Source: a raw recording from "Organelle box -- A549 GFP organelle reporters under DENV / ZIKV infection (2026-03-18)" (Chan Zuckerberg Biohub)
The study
Live A549 human lung adenocarcinoma cells, each well carrying one GFP-tagged organelle marker, were imaged in 3D every 6 h under Dengue virus, Zika virus or uninfected conditions. For this marker there are 9 Dengue fields (well C6), 9 Zika fields (D6) and 18 uninfected fields (A6, B6).

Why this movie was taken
It is one field of the Zika well D6, part of a systematic collection and not chosen for what it shows, so it may be uneventful. Left: GFP-tagged RAB11A, a marker for recycling endosomes, as a maximum projection that may not span the cells' whole depth; gamma 0.7, fixed contrast, brightest parts can saturate. Right: label-free phase, one plane. 0.353 µm per pixel. Only 4 frames, at 0, 6, 12 and 18 h after the first; filming began a few hours after virus was added, exact delay and dose not given. No channel reports which cells are infected. Cells can move, divide or detach unseen between frames. No correction for bleaching, drift or focus was added. Fields of one well may overlap and are not independent replicates.

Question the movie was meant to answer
Do the distribution and brightness of the RAB11A reporter, or the cells' shape and number, change over 18 h in a Zika-exposed well, and does any change differ from uninfected wells?

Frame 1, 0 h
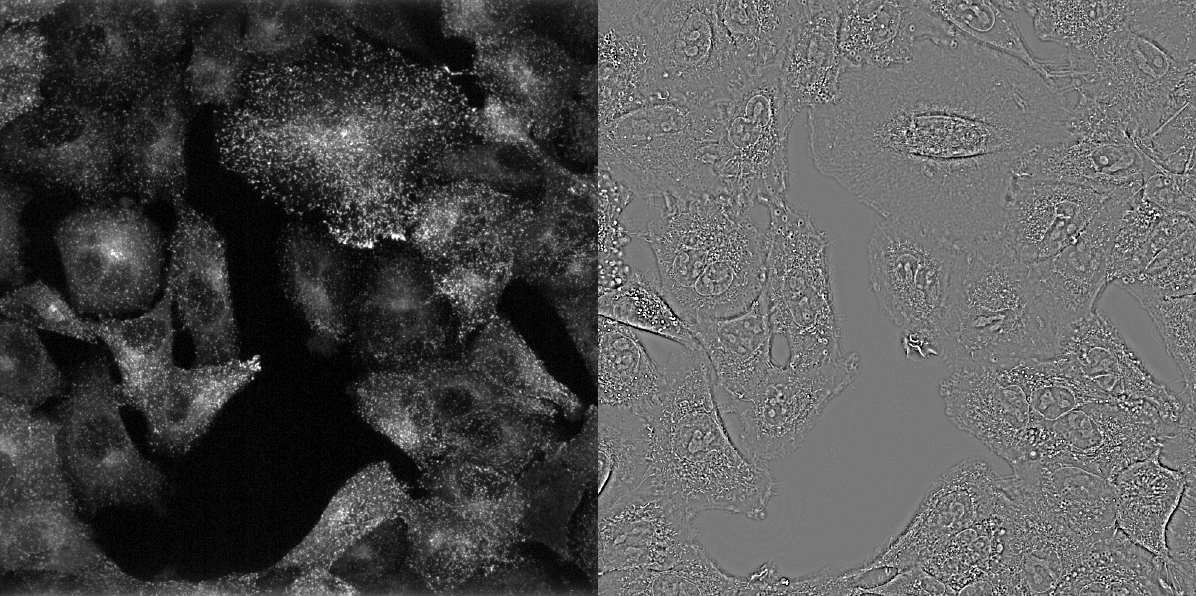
These A549 cells, a lung epithelial line, are running their recycling pathway. RAB11A is a small GTPase that, when GTP-bound, sits on recycling endosomes and recruits motor adaptors and tethers, so that internalised receptors and adhesion proteins return to the plasma membrane. These endosomes typically gather near the centrosome and travel outward along microtubules and actin. Zika remodels the ER to replicate and leaves through the secretory route. In other work its envelope protein overlapped RAB11-positive structures within minutes of entry (PMC6500006), and release of the more distant relative hepatitis C virus depends on RAB11A (PMC10747773), so the experiment asks whether this compartment shifts during exposure.

At this first time point the pathway looks organised. RAB11A marks hundreds of separate puncta per cell, spares the nuclei, and in several cells concentrates beside the nucleus, most clearly in a compact focus probably near the centrosome. It also clusters at two edges: the pointed tip of a cell reaching into the gap, and a margin of one very large, spread cell where it abuts or overlaps two dim neighbours. The large cell's truly free edge carries only sparse puncta, so peripheral clustering does not simply follow open space. The clusters may be sites of local membrane delivery, although folded or overlapping edges could add brightness. Reporter level varies widely between neighbours, which may reflect expression or cell thickness.

Phase shows mostly flat, attached cells with distinct nuclei and granular cytoplasm around an open gap. There is no widespread rounding or detachment, but infection status is unknown, so this serves as the field's early reference rather than an uninfected baseline.

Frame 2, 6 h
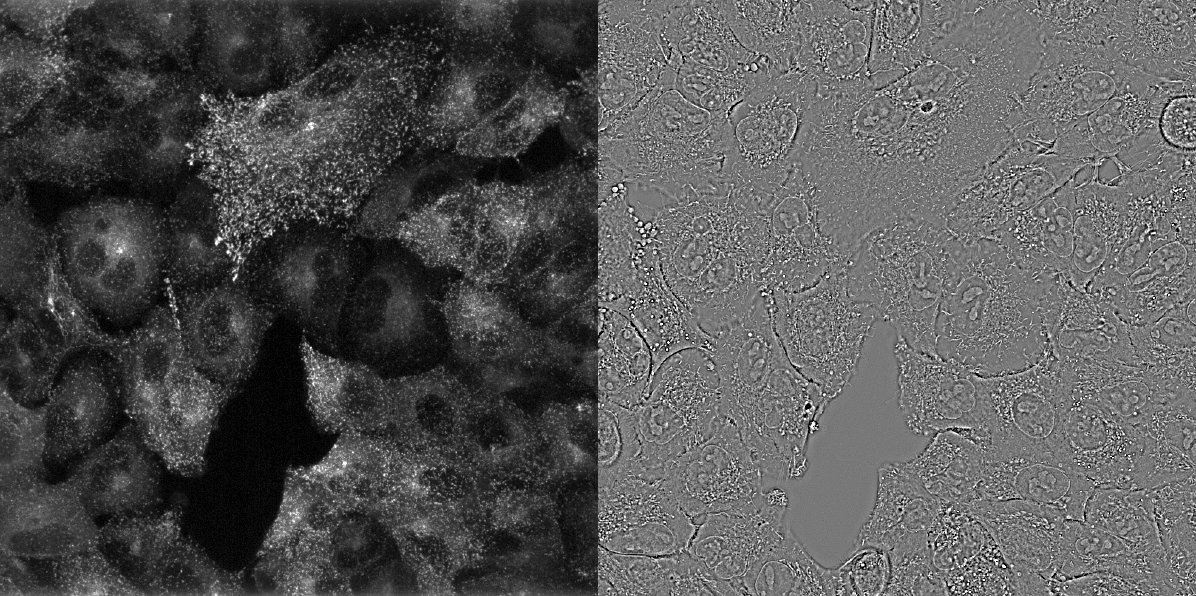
The epithelial sheet is closing its gap: cells on both sides have advanced or spread, leaving a cleft of about 1,800 µm² where there was an opening of about 6,000 µm². A549 cells normally crawl into free space, and division may have added cells, but 6 h sampling cannot separate these contributions.

RAB11A endosomes appear to be repositioned as cell edges change. The very large cell is now more angular, with dense, coarse puncta and short clusters along the side and tip facing the former gap. Neighbours already fill that space, and the clusters lie more than 20 µm from the remaining opening, so they accompany an edge being reshaped against other cells rather than a free front. The smaller cell has lost its bright pointed tip and now has a blunt front, so that accumulation was transient; a thin row of puncta beside a neighbour may mark a retracting process or a contact edge. This fits recycling toward remodelling membrane, although thin, overlapping edges could also concentrate signal.

The compact juxtanuclear focus persists in the rounded-outline cell, in which phase now resolves two large nuclei and a small third nucleus-like body. Most cells remain spread. A few are rounded in phase, possibly mitotic or detaching. Nothing here points specifically to Zika.

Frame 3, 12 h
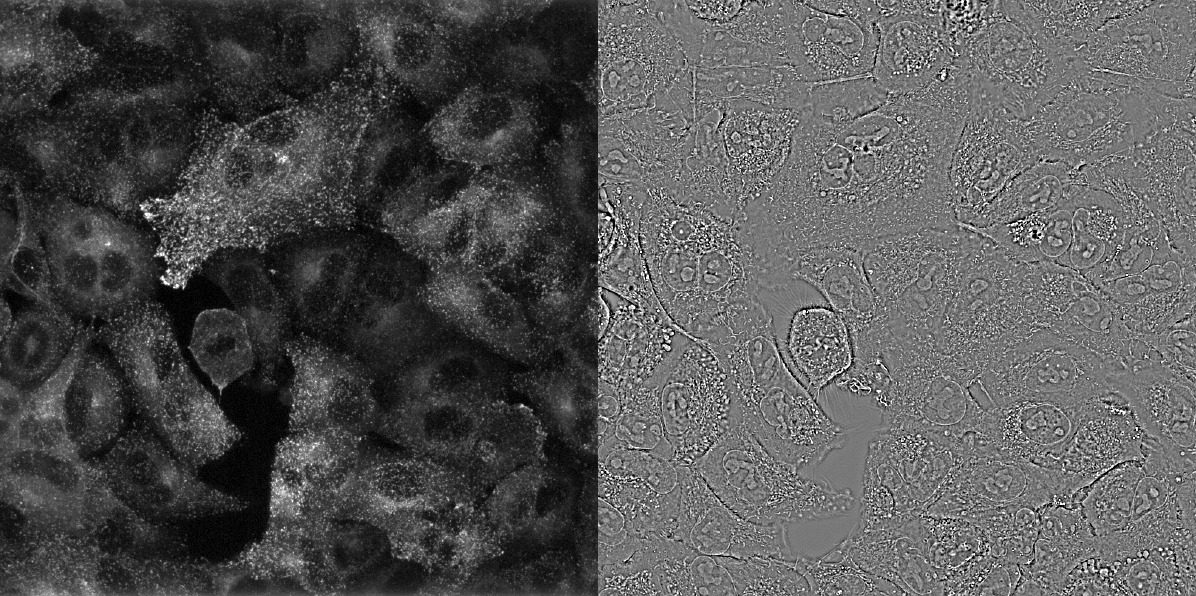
The epithelial cells keep reorganising around the gap. Cells bordering the lower cleft have lengthened and sent fronts across it, narrowing it, while a new space has opened nearby, where a cell has drawn in and separated from its neighbours. That compact cell, probably the one bordering the cleft at 6 h, has thick phase edges, a pointed tail and fine fibres radiating from it, resembling retraction fibres. Its RAB11A is mostly diffuse with a rim, with few distinct puncta, around an irregular dark centre. Mitotic rounding, with condensed chromosomes excluding the reporter, could explain this, as could stress-related detachment; its greater height would also blur endosomes in projection. An uninfected field of this dataset contains a similarly compact, tailed, largely diffuse cell, so this appearance does not require virus.

The very large cell has shifted its front by about 15 µm and narrowed from roughly 44 to 33 µm across its bright body. Dense RAB11A clusters remain at its front corners: one borders the new space, but the other abuts the cell with the juxtanuclear focus. Recycling endosomes therefore accompany the leading side of this cell whether or not the edge is free. The thin row of puncta beside a neighbour has disappeared, so it was transient. The juxtanuclear focus persists in its multinucleate-looking cell.

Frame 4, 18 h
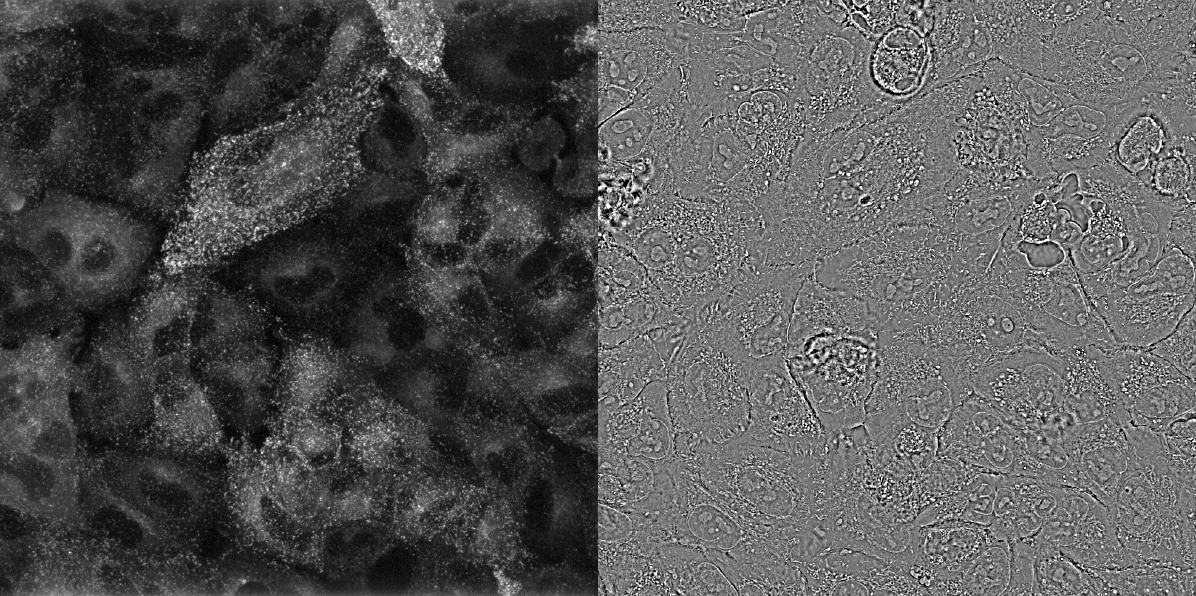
The epithelial sheet has nearly sealed: cells from both sides now meet across the former cleft, leaving only a small dark notch. The very large cell has narrowed a little further, and its RAB11A corner clusters have merged into a denser tip that is less distinct from the punctate cytoplasm but still bright. Its front had already touched neighbours while carrying clusters, so their weakening cannot be credited to contact or to loss of a free edge; the cell's slimmer shape and less edge folding could contribute.

In the cell with two large nuclei, the compact juxtanuclear focus is gone, its peak reporter signal having roughly halved while the rest of its cytoplasm stays about as bright. Its recycling hub has probably dispersed or moved out of the projected depth.

The compact cell is no longer recognisable. A broader, dim cell with separate puncta occupies its place, while phase still shows a thick, granular body there. It may have respread after mitosis, or neighbours may have covered a dying cell.

Elsewhere, several rounded cells have appeared in phase. Two lie side by side with a short RAB11A-bright bridge between them, possibly daughters finishing division. An existing granular cluster now contains large, smooth swellings around its nuclei, either vacuoles or blebs, although punctate RAB11A persists around them. Similar swellings are present at 18 h in two other fields of this Zika well and were not seen in three uninfected fields at that time. Zika can induce ER-derived vacuoles and death in other cells (PMC6971992), so a viral effect is plausible, but no marker shows that these cells are infected. The bright cell at the upper border probably moved in. Most cells remain spread with punctate RAB11A, so there is no uniform collapse of the compartment.

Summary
RAB11A-positive recycling endosomes return internalised receptors and adhesion proteins to the plasma membrane, travelling between a pericentrosomal hub and the cell edge. At 0 h, these A549 cells bordered a broad gap; RAB11A marked many cytoplasmic puncta, juxtanuclear foci in some cells, and dense clusters at a few edges. By 6 h the cells had reduced the gap to about a third through migration, spreading or division. One cell lost its bright tip, while the very large cell carried coarse clusters on the side facing the former gap. At 12 h those clusters sat at its shifted front, and a compact cell with mostly diffuse reporter stood in a new space. By 18 h the sheet had nearly sealed, the large cell had narrowed with less distinct edge clusters, and one cell had lost its juxtanuclear focus. Several cells were rounded and one group held large smooth swellings, but most stayed spread with punctate RAB11A. Gap closure also occurs in uninfected fields; the late swellings are the best candidate for a viral effect.

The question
RAB11A distribution changes in individual cells: edge clusters shift and become less distinct (0–18 h), the compact cell becomes mostly diffuse (12 h), and a prominent juxtanuclear focus is lost between 12 and 18 h. Mean reporter signal over cell-covered area hardly changes (about 1% lower at 18 h); it fell 8–16% in three uninfected fields and 6–24% in two other Zika fields, and punctum density fell modestly in all six. Neither separates the conditions. Cells cover more area in every field compared, so closure is not Zika-specific; cell number was not counted. Strongly contrasted, thick or rounded material in phase covers about 2–6% of the three Zika fields at 18 h and under 1% of the three uninfected fields, and smooth swellings were seen only in the Zika fields. This suggests a late difference in cell shape, but the Zika fields come from one well, start more crowded and carry no infection marker, so it is not proof.

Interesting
1. Groups of cells develop large smooth swellings beside nuclei and granular cytoplasm by 18 h in three fields of the Zika well, and none were seen in three uninfected fields. Zika induces ER-derived vacuoles and paraptosis-like death in other cells (PMC6971992); blebbing or injury in crowded cells could look similar. Confidence that the fields differ is moderate; that virus causes it, low. Viral antigen staining with ER and membrane markers would tell.

2. The large cell concentrates RAB11A along the side toward which its front shifts, even where that side touches neighbours, while its free edge at 0 h carried few puncta. Recycling may supply integrins or membrane to a remodelling front; in A549 cells, depleting the RAB11 effector RCP slows migration (PMC5739595). The association is moderately sure within this cell; causation is not. Minute-scale imaging with a membrane marker would separate delivery from edge folding or overlap.

3. One cell with two large nuclei and a small third nucleus-like body keeps a compact RAB11A focus until 12 h and loses it by 18 h. A large binucleate cell in an uninfected field keeps its focus throughout, so multinucleation is not Zika-specific. Whether focus loss reflects virus, centrosome changes or focal depth is unknown; confidence is low. Centrosome, DNA and viral markers with full-depth stacks would distinguish these.

